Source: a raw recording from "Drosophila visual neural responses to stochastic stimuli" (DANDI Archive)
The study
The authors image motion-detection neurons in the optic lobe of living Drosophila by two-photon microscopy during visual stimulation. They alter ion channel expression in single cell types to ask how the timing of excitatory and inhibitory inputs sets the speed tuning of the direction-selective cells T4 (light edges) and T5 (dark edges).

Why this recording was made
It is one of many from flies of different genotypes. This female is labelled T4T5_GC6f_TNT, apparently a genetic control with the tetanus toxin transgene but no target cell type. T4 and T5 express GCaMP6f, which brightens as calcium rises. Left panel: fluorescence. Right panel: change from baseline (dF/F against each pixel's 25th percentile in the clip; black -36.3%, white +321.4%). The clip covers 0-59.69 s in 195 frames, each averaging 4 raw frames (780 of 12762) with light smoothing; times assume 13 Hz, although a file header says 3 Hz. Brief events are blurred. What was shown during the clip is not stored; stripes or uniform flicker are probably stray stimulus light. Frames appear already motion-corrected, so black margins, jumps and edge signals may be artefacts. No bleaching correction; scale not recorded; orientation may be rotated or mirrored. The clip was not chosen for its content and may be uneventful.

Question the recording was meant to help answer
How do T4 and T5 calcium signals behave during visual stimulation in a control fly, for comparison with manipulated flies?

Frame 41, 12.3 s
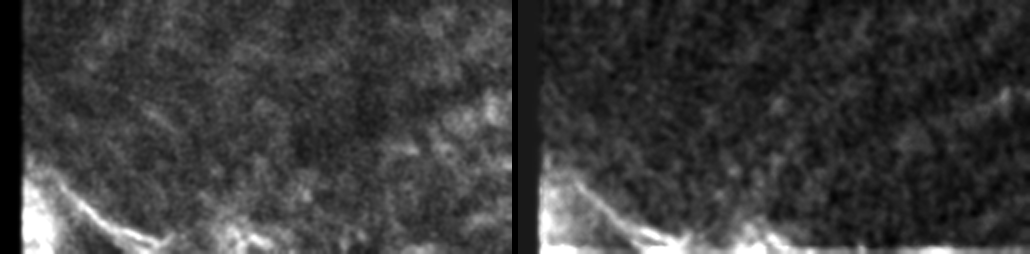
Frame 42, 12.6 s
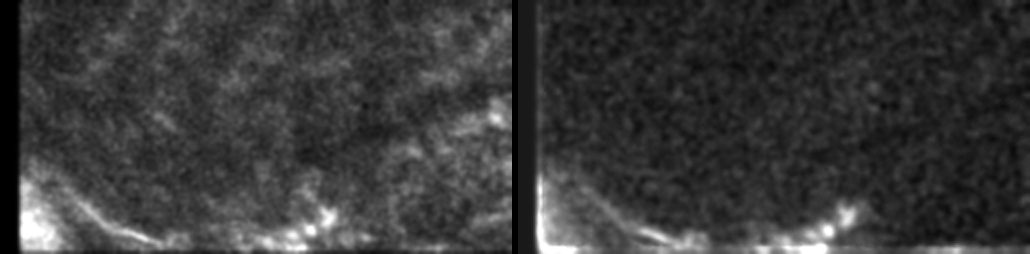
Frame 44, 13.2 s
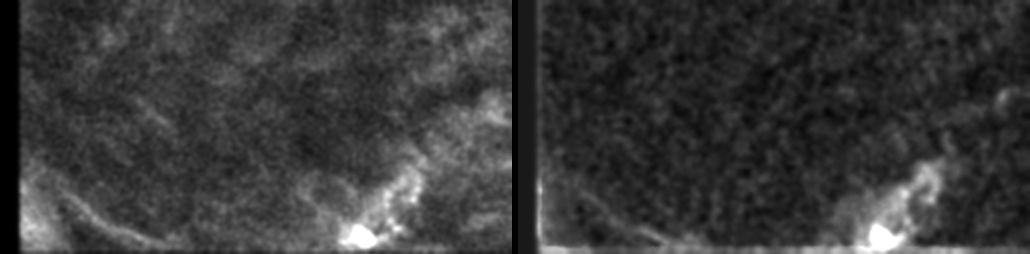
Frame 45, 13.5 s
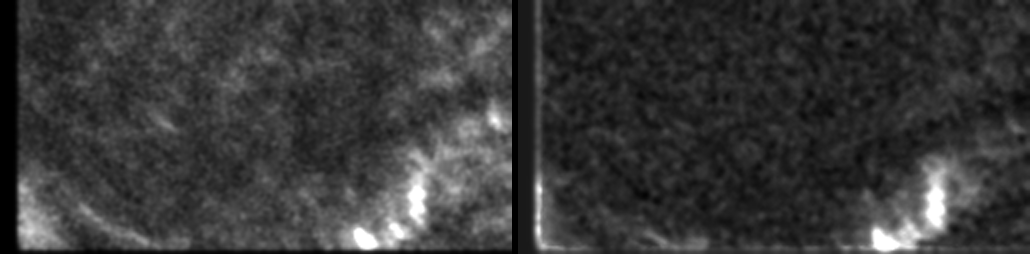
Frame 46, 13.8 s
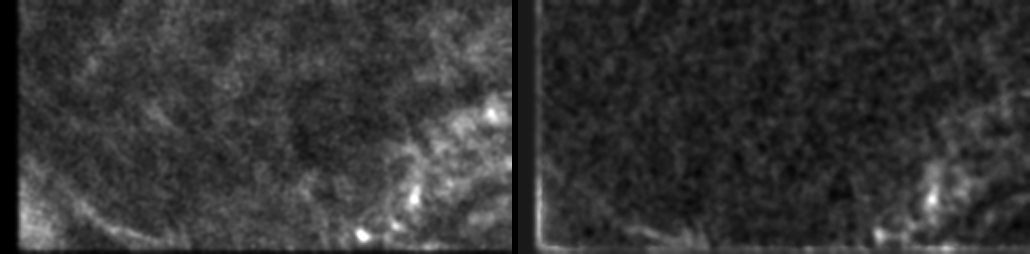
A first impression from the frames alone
The two travel directions recruit different arbors along the same strip. Seen: in the first strong front the short beaded column peaks at 13.5 s (dF/F about 1.7) and the opposite-arbor edge reaches only about 0.3. In the reversed strong front at 33.5 s the edge reaches about 2.0 and the column about 0.5. The two weak fronts favour the same arbors as the strong front in their direction. Known: neighbouring lobula plate layers hold T4/T5 cells with opposite preferred directions. Inference: the column and the edge could be adjacent layers, seen within one small field without layer markers. The stimulus record is absent and there are only two passages each way.

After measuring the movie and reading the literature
Opposite sweeps light two neighbouring fly brain bands
In one fly, activity in motion-detecting nerve endings ran along one thin band in one direction and back along the neighbouring band in the other (two passages each way, four of four favouring the expected band), which fits the known layered layout of these cells.

What could not be tested comes first. There is no layer marker, no stimulus file, and no later repeat in this fly. None of the five other movies shows an equally clean case; one Mi1 control reverses travel, but its main strip answers both directions. The claim is therefore limited to one fly.

In flies, T4 cells report moving light edges and T5 cells moving dark edges. Each has four direction subtypes, each ending in one of four stacked lobula plate layers (established; stated). The first reader saw activity run along a strip of arbors and back again using different arbors, and suggested two such layers.

The observation holds. After registration and fresh dF/F, a strong and a weak front run left to right (frames 41-47, 80-84), and a strong and a weak front run back (109-114, 149-153). The strong fronts define two continuous parallel bands, the forward one lower at eight of eight positions. The weak fronts are the independent test, and both favour the predicted band: none of 105 quiet windows is as extreme as either, and none of 470 quiet window pairs matches the strong/weak correlation of 0.52. Some measures are less tidy. A wider window makes the last front marginal (1 of 85 quiet windows matches it), one of eight weak-front positions is reversed, the two weak maps are not anticorrelated (r = 0.08), and an undirected response at clip start raises both bands, slightly favouring the reverse one.

Processing is unlikely to have made this. Averaging four raw frames blurs time equally in both directions and would mix bands, not separate them. Focus is similar in both strong fronts, and dropping saturated pixels changes little. Excerpting is the real limit: 780 of 12762 raw frames leave one strong and one weak passage each way.

The stimulus is partly recoverable. The dim backgrounds of five other flies share one light/dark cycle, and this movie's faint background follows it (r = 0.62, best at zero lag). The strong fronts fall as it brightens, the weak ones as it darkens. I infer light then dark edges in one direction, followed by both in the reverse direction, a type of series used elsewhere to choose regions.

The best explanation is two adjacent, opposed lobula plate layers, about 0.85. Different edge paths across the eye remain possible (0.07). Layer, cell type and cause are inferred. Published per-pixel maps already show this arrangement (PMC5582866; also); the source paper could not be opened. Nothing biological is left as new.

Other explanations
1. Focus or registration picks different arbors. Against: similar focus in both strong fronts, shifts of at most 2.5 px against 9-25 px band separation, no focus link in 125 quiet frames (r = 0.04). About 0.03.
2. Edges took different paths in visual space, so different retinotopic positions lit up rather than different direction subtypes. For: stimulus not stored; other flies give no clean case. Against: bands run side by side along the travel axis, and both lie within a whole-screen light cycle. Not excluded. About 0.07.
3. Chance or adaptation between single passages. Against: the weak fronts independently repeat the preference (0 of 105 windows, 0 of 470 pairs). About 0.02.
4. Dendrites rather than lobula plate endings. Established knowledge: direction subtypes intermingle there, so clean bands are not expected. About 0.02.
5. Spontaneous waves. Against: timing fits the light cycle shared with five flies. About 0.01.

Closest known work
Nearest: PMC5582866 (opened by passages), eLife 2017. All T4/T5 labelled; per-pixel vector-sum maps for four grating directions, near-identical preference within each lobula plate layer (Fig 4a caption), similar selectivity with ON and OFF edges (Fig 4d), layers 1-4 named, citing Maisak et al. 2013. Same: neighbouring bands of opposite preference. Differs: known stimulus, 5 flies for the preferred-direction histogram, trial structure. Left as new here: nothing biological, only that the border shows in single sweeps.
PMC5047565 (opened by passages), PLoS One 2016: each cardinal direction activates specific sublayers of T4/T5 terminals. Differs: gratings, GCaMP5, focus on diagonals.
PMC13211874 (opened by passages), eLife 2026: T4/T5 recordings start with ON and OFF edges in four directions for ROI selection. Same kind of stimulus as inferred here; different question.
PMC5997761, PMC6361130: openings only; each subtype projects to one of four layers.
Maisak et al. 2013: not in the collection, known by citation.

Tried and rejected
Depth or registration as cause: rejected. Saturation and use of the maximum: rejected.
Light/dark index correlation in the other movies: rec_15982190 0.12, rec_15982702 0.22, rec_15983302 0.23, rec_15982750 0.28, rec_15982684 0.22, at or near the edge of the shifted-map null (p 0.225, 0.089, 0.047, 0.019, 0.063; uncorrected for five tests). Not claimed as replication; rec_15982750 also drifts over the clip. A refined test in rec_15983302 gave 0.55, but its main strip is not split by direction.
The earlier R2 result (z -2.2, wide window) is replaced by a window-matched test on the frames of the front, and both are reported.
The first reader's all-raw-frames test could not be done.

